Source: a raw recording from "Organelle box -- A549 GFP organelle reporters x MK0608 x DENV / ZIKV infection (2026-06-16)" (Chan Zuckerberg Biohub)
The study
Live A549 human lung adenocarcinoma cells, each well with one GFP organelle marker and one mCherry virus reporter, were filmed uninfected or infected with dengue (DENV) or Zika virus, with MK-0608, an inhibitor of viral genome replication, or DMSO (vehicle).

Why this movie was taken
It is one of 16 fields from well C2 (DENV, DMSO), not chosen for what it shows; fields may overlap. Companion wells with this marker are uninfected with DMSO, uninfected with 30 uM MK-0608, and DENV with MK-0608. Top left: GFP-TOMM20 (mitochondrial outer membrane), a maximum projection that may miss part of the cells' depth. Top right: label-free phase, one plane. Bottom left: mCherry reporter pAL40, a DENV infection sensor; from general knowledge, not the record, such sensors are anchored in the endoplasmic reticulum and enter the nucleus once cut by viral protease. Bottom right: merge, GFP green, mCherry magenta. Spinning-disk confocal, 0.353 µm per pixel. Four frames at 0, 6, 12 and 18 h after the first; filming began a few hours after virus addition, dose not given. Cells can move, divide or detach unseen between frames. Contrast is fixed, gamma 0.7; bright parts may saturate. No bleaching, drift or focus correction was added.

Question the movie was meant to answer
Do sensor location and brightness, mitochondrial arrangement, and cell shape or number change over 18 h in the dengue-infected, vehicle-treated well, and do cells differ?

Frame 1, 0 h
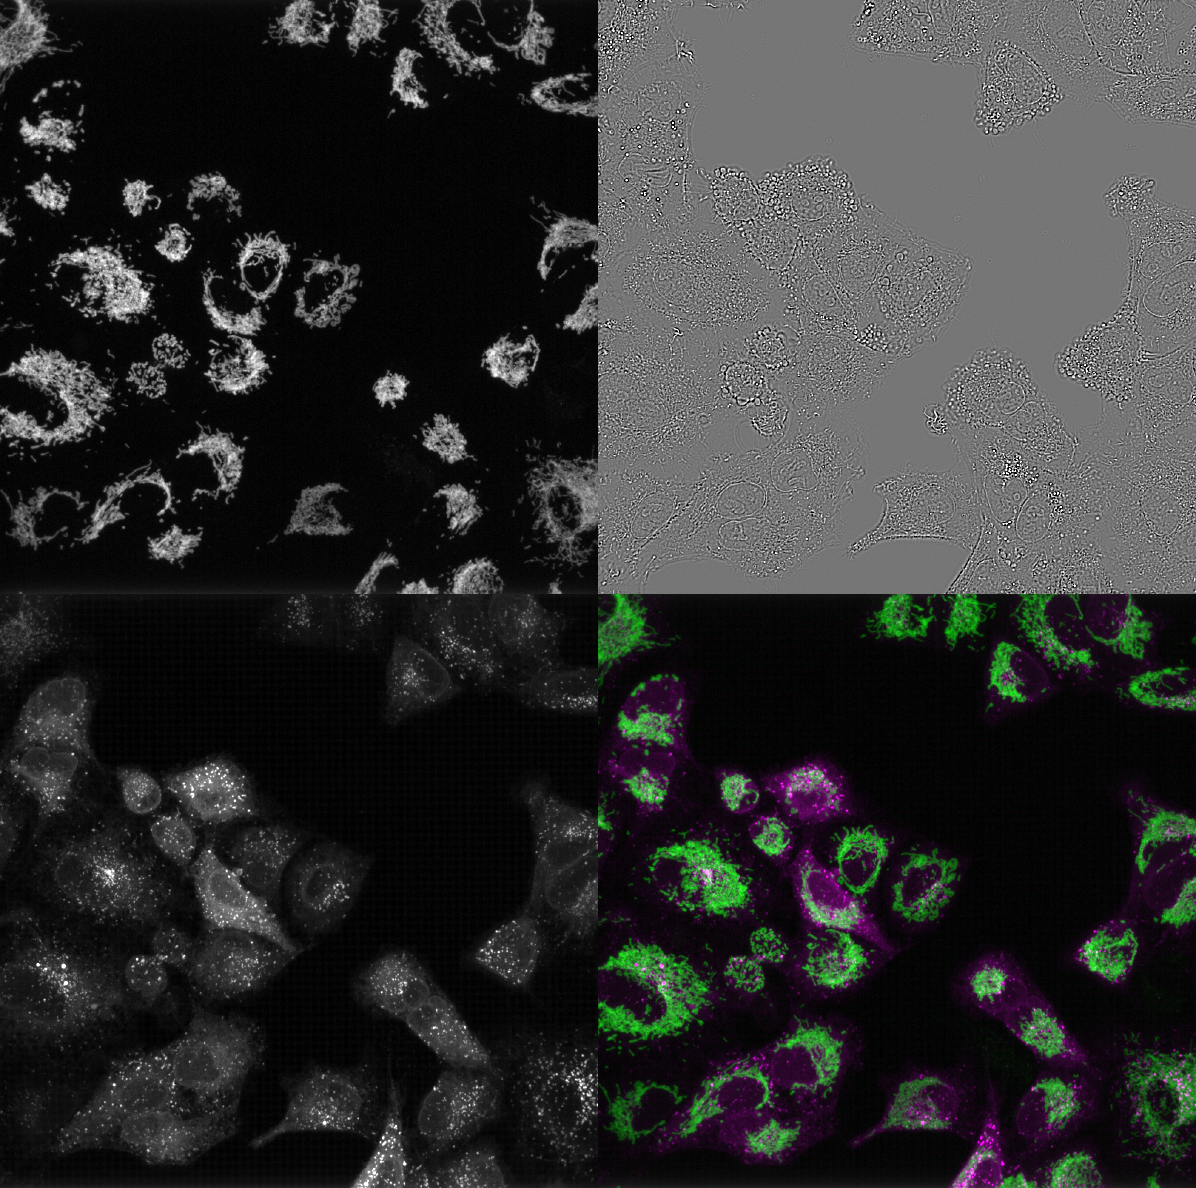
These A549 lung epithelial cells are in the first hours of possible dengue infection, and none yet shows a nucleus clearly brighter in sensor than its cytoplasm. Dengue RNA is translated at the endoplasmic reticulum into a polyprotein that the viral NS2B-NS3 protease helps cut. In related ER-anchored sensors the same cut frees the fluorescent protein to enter the nucleus [PMC9640912]. Here a thin rim of sensor outlines many nuclei, as expected of a protein held in the ER and the nuclear envelope continuous with it. No drug is present to restrain replication.

Besides the rim, the sensor is a cytoplasmic haze with bright puncta, and its level differs several-fold between neighbours, probably from unequal expression. Uninfected wells show the same puncta, so they are not evidence of infection; they are possibly mCherry accumulating in lysosomes. Some nuclei, as in the bright spindle-shaped cell, carry moderate signal, which could be leak, out-of-focus cytoplasm or early cleavage.

TOMM20 marks mitochondria packed beside or around nuclei, with separate tubules reaching outward in the large, spread cells. Two small, rounded, blebbing cells hold short, scattered mitochondria; they are probably recent daughters, though stress could look similar. Most cells lie flat in loose islands beside bare substrate, a mostly healthy, subconfluent culture. In other work, dengue protease cleaves mitofusins [PMC4696832] while NS4B promotes mitochondrial elongation, so the network could shift either way.

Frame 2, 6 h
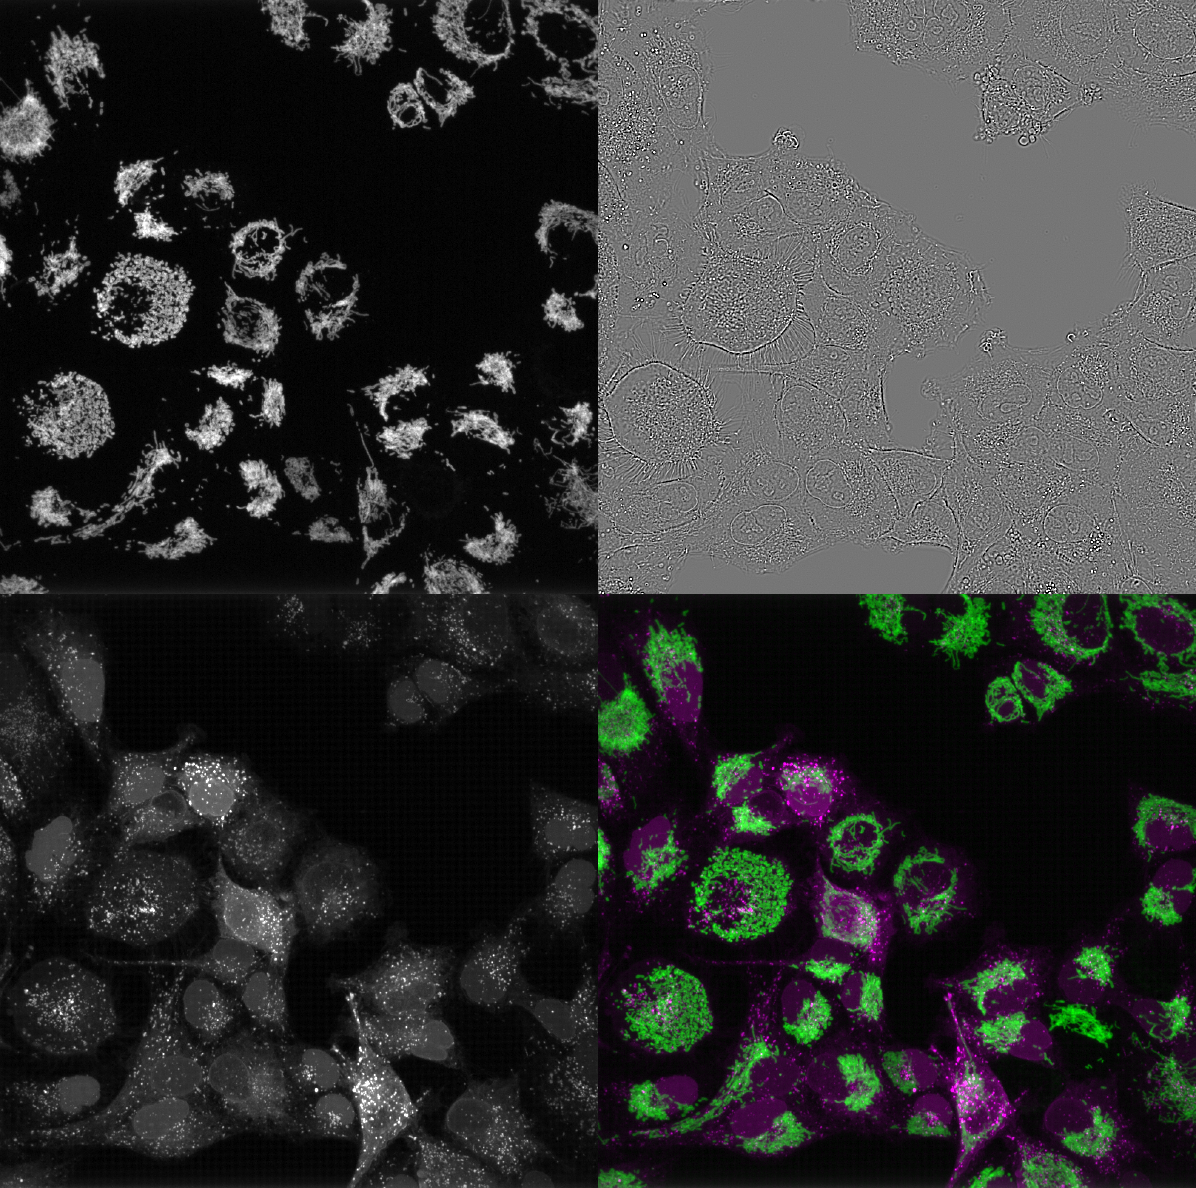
Many cells have now moved some sensor into their nuclei, the change expected if viral NS2B-NS3 protease is cutting mCherry free of its anchor. Smooth nuclear signal exceeds the surrounding cytoplasm in cells along the left edge and in the lower islands, and the pale nuclei of 0 h have no match for it. Uninfected wells at this time still keep the sensor outside the nucleus, so simple leak is unlikely and dengue polyprotein is probably being made. Cells differ: the two with ring-like mitochondria at the island's edge have nuclei no brighter than their cytoplasm, and a third, in the upper island, keeps a dark, rimmed nucleus in a bright cytoplasm, perhaps because of later or no infection.

Two large, spread cells have rounded up, leaving radial retraction fibres, and their mitochondria are now short pieces spread through the body. Neither shows a nuclear outline in phase or sensor, and diffuse sensor fills each cell evenly, as when the nuclear envelope breaks down; they are probably in mitosis, though no chromosomes can be made out. Elsewhere tubular networks persist, so nuclear sensor does not yet go with fragmentation. The two small cells with scattered mitochondria are gone as such; nearby spread cells may be them, supporting recent division. A single cell beside the upper gap is now an adjoining pair, probably daughters.

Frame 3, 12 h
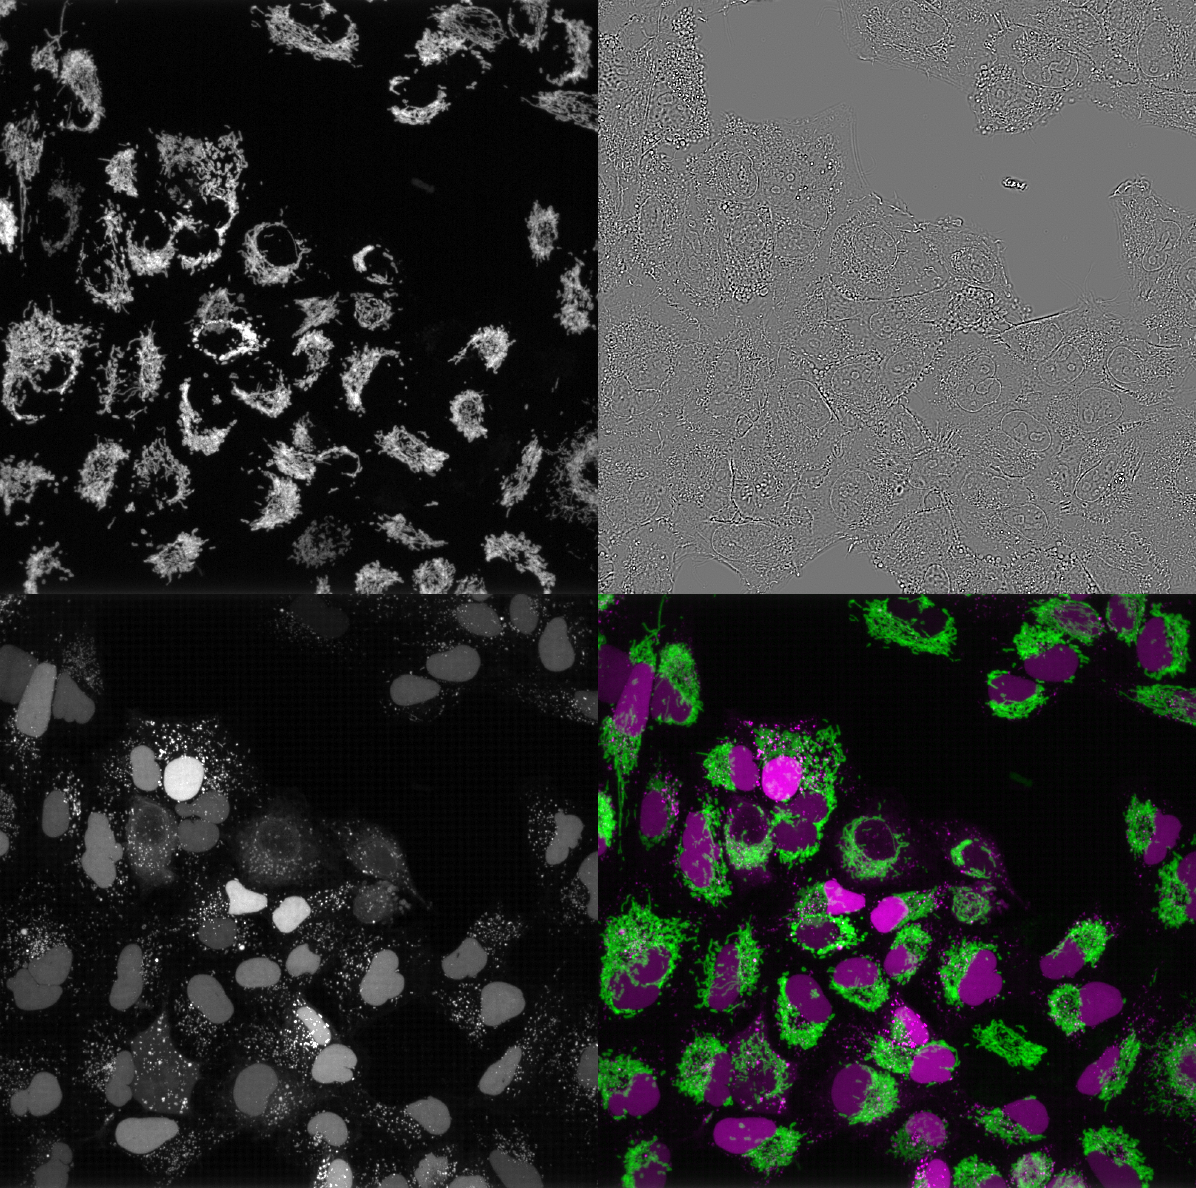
Most of these cells have now moved nearly all their diffuse sensor into the nucleus: the cytoplasmic haze has fallen to puncta while nuclei stand out, typically about tenfold brighter than their surroundings. Uninfected wells show no such shift, so this is widespread NS2B-NS3 cleavage, and so viral protein synthesis, rather than leak. The brightest nuclei lie near where the sensor-rich cells were at 6 h, including two close pairs that may be daughters, so brightness probably reflects sensor supply more than viral load.

Cells still differ. The ring-mitochondria cell and one in the upper island keep rimmed nuclei darker than their cytoplasm, suggesting later or no infection; the edge neighbour with crescent mitochondria holds similar levels in both. One angular cell in the lower island has sensor spread evenly with no nuclear boundary, so it is probably in mitosis, its freed mCherry released by envelope breakdown. Another there has mitochondria but no visible sensor and cannot report.

Mitochondria remain largely tubular, with only a few cells showing clumped or short ones, so cleavage has not brought general fragmentation. Spread cells with networks have replaced the two rounded cells, favouring mitosis over lasting stress. Some nuclei are indented, often beside clustered organelles; viral membranes could contribute, but lobed nuclei also occur without infection. Cells have filled most of the lower gap without obvious mass loss.

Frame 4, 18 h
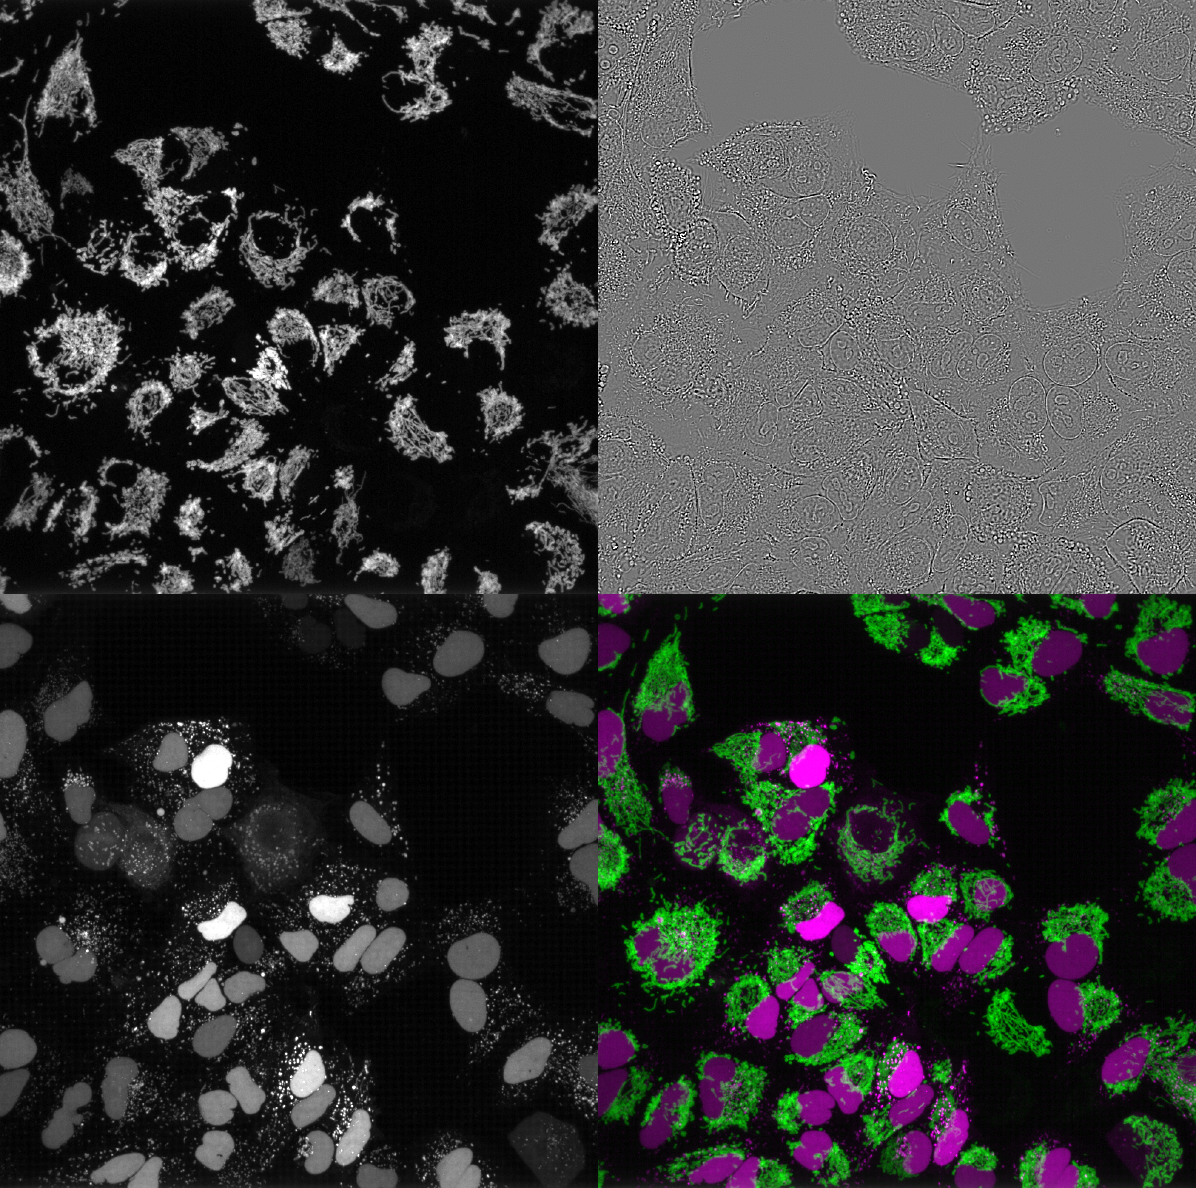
Sensor cleavage has become nearly universal, though not quite, and these cells show no obvious mass loss. At the island's edge, the crescent-mitochondria cell, balanced between nucleus and cytoplasm at 12 h, now has a strongly nuclear signal, favouring later infection or slower protease build-up. Its ring-mitochondria neighbour still excludes sensor from the nucleus, and so does the unconverted cell in the upper island, now beside a small round cell with evenly spread sensor that may be its sister; both lagging cells are probably uninfected or late. The three brightest nuclei have each brightened further, as expected if new sensor is still being made and cut, though nuclear compaction could add to it.

Converted nuclei have risen from roughly 41 to 49 in the field, some in close pairs. One cell in the lower island has pulled in, with retraction fibres and sensor filling it without a nuclear boundary, as in mitosis. Division therefore probably continues, though migration and late conversion also raise the count, and the edge cell now reaches across toward the upper gap's far side. Virus-driven killing is not yet outpacing growth.

Mitochondria are still mainly tubular, with only a few short or clumped. The sensor-negative cell also has long tubules, and networks in uninfected wells look alike, so no dengue-specific elongation or fragmentation is evident here.

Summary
Dengue RNA is translated at the endoplasmic reticulum into a polyprotein cut partly by viral NS2B-NS3 protease. In related ER-anchored sensors the same protease frees the fluorescent protein to enter the nucleus, from about 8 h after infection [PMC9640912]. At 0 h these A549 cells held the sensor in cytoplasm and around the nuclear rim, at levels differing several-fold. By 6 h nuclei outshone cytoplasm in many cells, and by 12 h most had lost their haze and kept only puncta outside the nucleus. By 18 h conversion was nearly universal, and the three brightest nuclei had brightened further, probably from continued synthesis and cleavage. The steady shift from cytoplasm to nucleus fits viral protease accumulating.

The cells kept spreading and probably dividing. Two large cells were rounded at 6 h, without nuclear outlines and with short, scattered mitochondria, and spread cells occupied their places at 12 h, as expected of mitosis; single cells at 12 and 18 h also had sensor spread evenly with no nuclear boundary. TOMM20 showed mainly tubular mitochondria throughout, and no obvious mass loss followed, so the infected culture tolerated viral protein production through this window.

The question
Largely answered for the sensor. It is cytoplasmic at 0 h, increasingly nuclear at 6 h and strongly nuclear at 12 and 18 h. In the uninfected fields examined, with DMSO or MK-0608, it stayed outside nuclei to 18 h, so the shift depends on virus; in one infected field with MK-0608 it came later and weaker but still occurred, as expected if the drug limits replication without fully stopping viral protein production. Another infected DMSO field behaved like this one. Cells differ: a ring-mitochondria cell and a cell in the upper island still exclude sensor from the nucleus at 18 h, a crescent-mitochondria cell converts between 12 and 18 h, and one cell has no visible sensor. Mitochondria show no uniform rearrangement, and their networks resemble those in uninfected wells, though subtle changes could be missed. Cells spread, and converted nuclei rise from roughly 41 at 12 h to 49 at 18 h, but migration and late conversion prevent a firm count of divisions or deaths.

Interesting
First, two cells stay unconverted among converted neighbours. They may have escaped infection, or interferon signalling may restrain the virus. The lag is clear, its cause unknown. Staining for dsRNA, NS3 and an interferon-induced protein after filming would separate these.

Second, the large left-hand cell rounded at 6 h seems to be replaced by one large cell with two touching nuclei at 12 and 18 h. This could be failed cytokinesis or mitotic slippage, with or without viral help. Confidence is low, because identity across gaps and overlapping cells are uncertain. Imaging every 10 minutes with DNA and membrane labels, in infected and uninfected cells, would test it.

Third, sensor puncta persist after the diffuse cytoplasmic pool clears, and uninfected cells have them too. They may be lysosomal mCherry that no longer reports cleavage. The persistence is clear, the compartment a guess. LAMP1 co-imaging and a cleavage-resistant sensor would test it.

